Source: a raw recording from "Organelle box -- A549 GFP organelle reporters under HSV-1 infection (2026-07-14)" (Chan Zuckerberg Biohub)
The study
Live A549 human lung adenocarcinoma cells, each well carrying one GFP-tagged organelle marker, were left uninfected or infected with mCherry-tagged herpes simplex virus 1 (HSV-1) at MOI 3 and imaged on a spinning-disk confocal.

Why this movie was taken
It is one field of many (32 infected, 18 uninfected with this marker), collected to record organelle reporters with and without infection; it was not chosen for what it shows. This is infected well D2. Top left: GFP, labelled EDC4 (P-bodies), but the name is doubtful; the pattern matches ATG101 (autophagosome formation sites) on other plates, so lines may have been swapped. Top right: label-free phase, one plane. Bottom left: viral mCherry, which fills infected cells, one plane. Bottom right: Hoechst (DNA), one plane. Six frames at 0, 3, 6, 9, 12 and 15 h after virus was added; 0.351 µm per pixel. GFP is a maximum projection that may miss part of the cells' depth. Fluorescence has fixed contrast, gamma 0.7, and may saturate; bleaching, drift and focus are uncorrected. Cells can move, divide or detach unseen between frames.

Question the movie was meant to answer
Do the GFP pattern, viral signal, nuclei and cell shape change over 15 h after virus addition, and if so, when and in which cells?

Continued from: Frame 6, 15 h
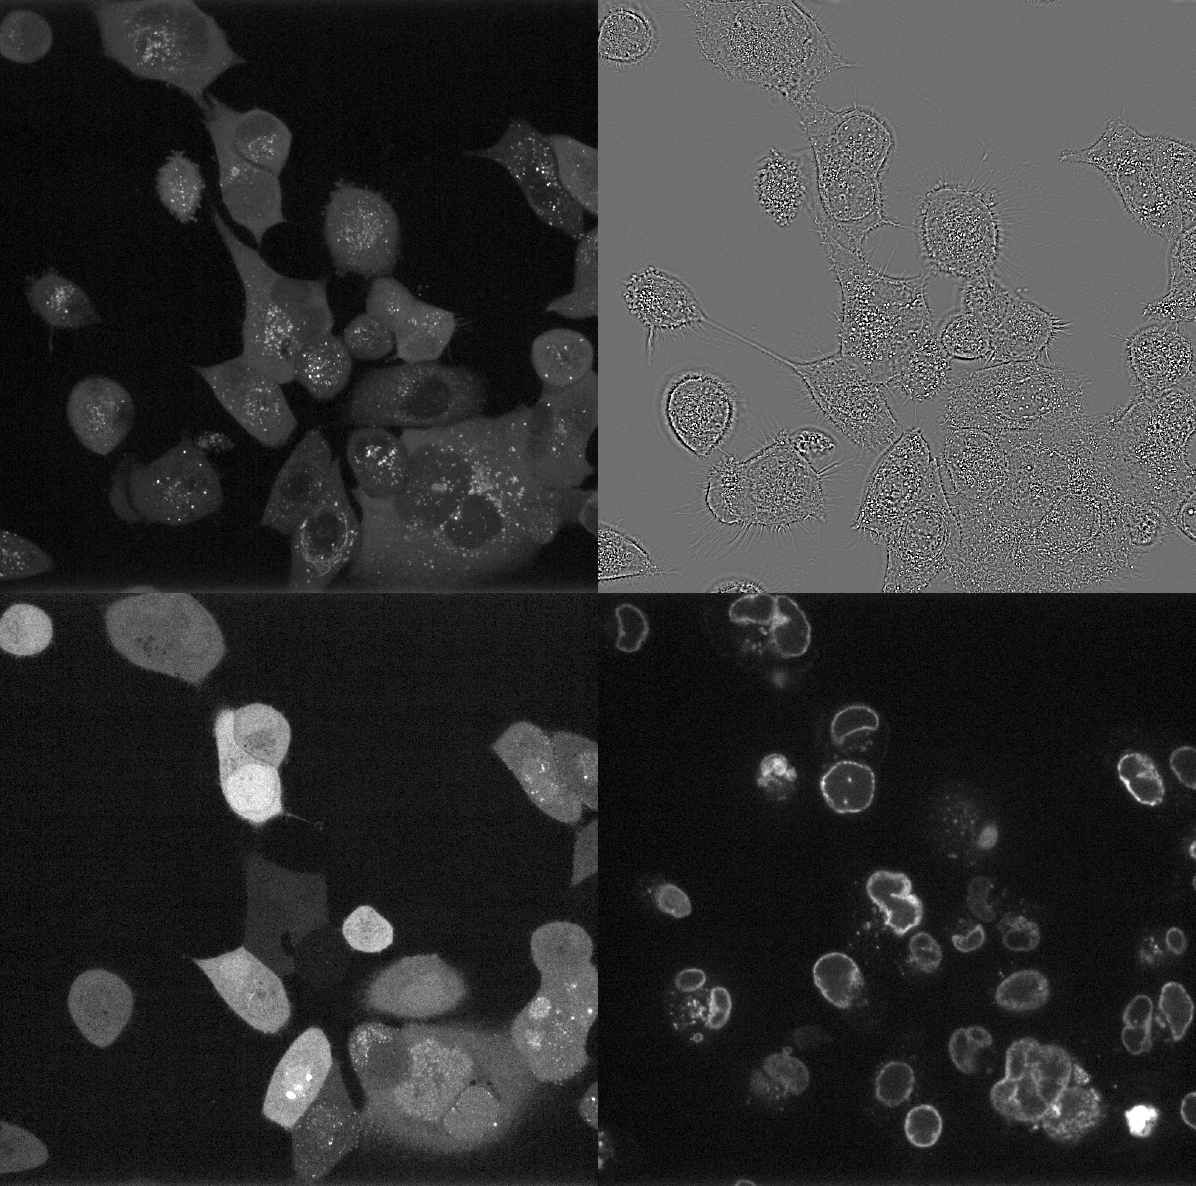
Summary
HSV-1 turns the host nucleus into a genome-replication site, and viral proteins then accumulate. In these A549 cells that programme ran on staggered clocks. No cell showed mCherry at 0 or 3 h, but by 3 h cells had begun to retract and one nucleus, in the cell that later led in mCherry, already held DNA-poor cavities. At 6 h a few cells were positive, with Hoechst-stained DNA pushed to the nuclear rim, consistent with replication compartments displacing chromatin. About fourteen cells were positive at 9 h and most by 15 h, when a few still showed none. In the first strong cell, a divided nucleus became one round cavity between 12 and 15 h. Unequal genome delivery, differing host states or later cell-to-cell spread could explain the stagger. The island meanwhile broke into narrower, rounded cells, covering 64% of the field at 0 h and 39% at 15 h. Two other infected fields shrank alike, while two uninfected fields filled in, with cells still dividing. The GFP protein stayed partly diffuse and partly in puncta; these became finer or fewer in some cells but stayed numerous in others, so whether it marks P-bodies or autophagosome formation sites remains open.

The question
The movie answers it largely, for three of the four readouts. mCherry appears between 3 and 6 h in a few cells and spreads to most by 15 h. Nuclear hollowing accompanies or precedes it, first in the strong cell and later in the spindle, tapered and triangular cells; rimmed nuclei stayed rare in the uninfected fields. Cell shape changes from 3 h, before mCherry, and only in virus-exposed wells, so exposure to virus is the likely cause. Because persistently negative cells such as the binucleate one also retract, the movie cannot say whether each shrinking cell is itself infected. GFP changes are inconsistent: the giant infected cell keeps many foci, while a negative cell loses most of its ringed foci after 9 h. Puncta per cell area also fell in uninfected fields, so no GFP response can be credited to infection, and the marker's identity stays uncertain.

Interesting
1. Chromatin displacement can precede mCherry. The first strong cell had nuclear cavities at 3 h but mCherry only at 6 h, and the spindle cell's neighbour had a rimmed nucleus at 12 h but clear mCherry only at 15 h. The tagged product may be expressed late, or need time to mature. I am fairly confident of the order in these cells. Test it with a live ICP8 reporter, finer time sampling and a viral polymerase inhibitor.

2. mCherry does not simply fill cells. It is stronger over the nucleus in the first strong cell from 9 h and in its rounded neighbour at 12 and 15 h, and granular in the giant cell's nucleus from 9 h. It forms bright foci within the spindle cell's nuclear outline at 12 and 15 h. Fine specks mark two other nuclear outlines before diffuse signal is clear, and at 15 h the zone crowded with GFP foci is dim in two cells. This could mark replication or assembly sites, with vesicles excluding the product. Confidence is moderate, from single planes; z-stacks with ICP8, capsid and lysosome staining would test it.

3. The lower-left cell with ringed GFP foci loses many and contracts by 15 h, with mostly solid nuclei and no detectable mCherry. Abortive or late infection, or signals from neighbours, are possible; imaging stress is less likely because uninfected fields kept spreading. Confidence in the cause is low. Compare UV-inactivated-virus wells, then stain for ICP4, EDC4 and ATG101.

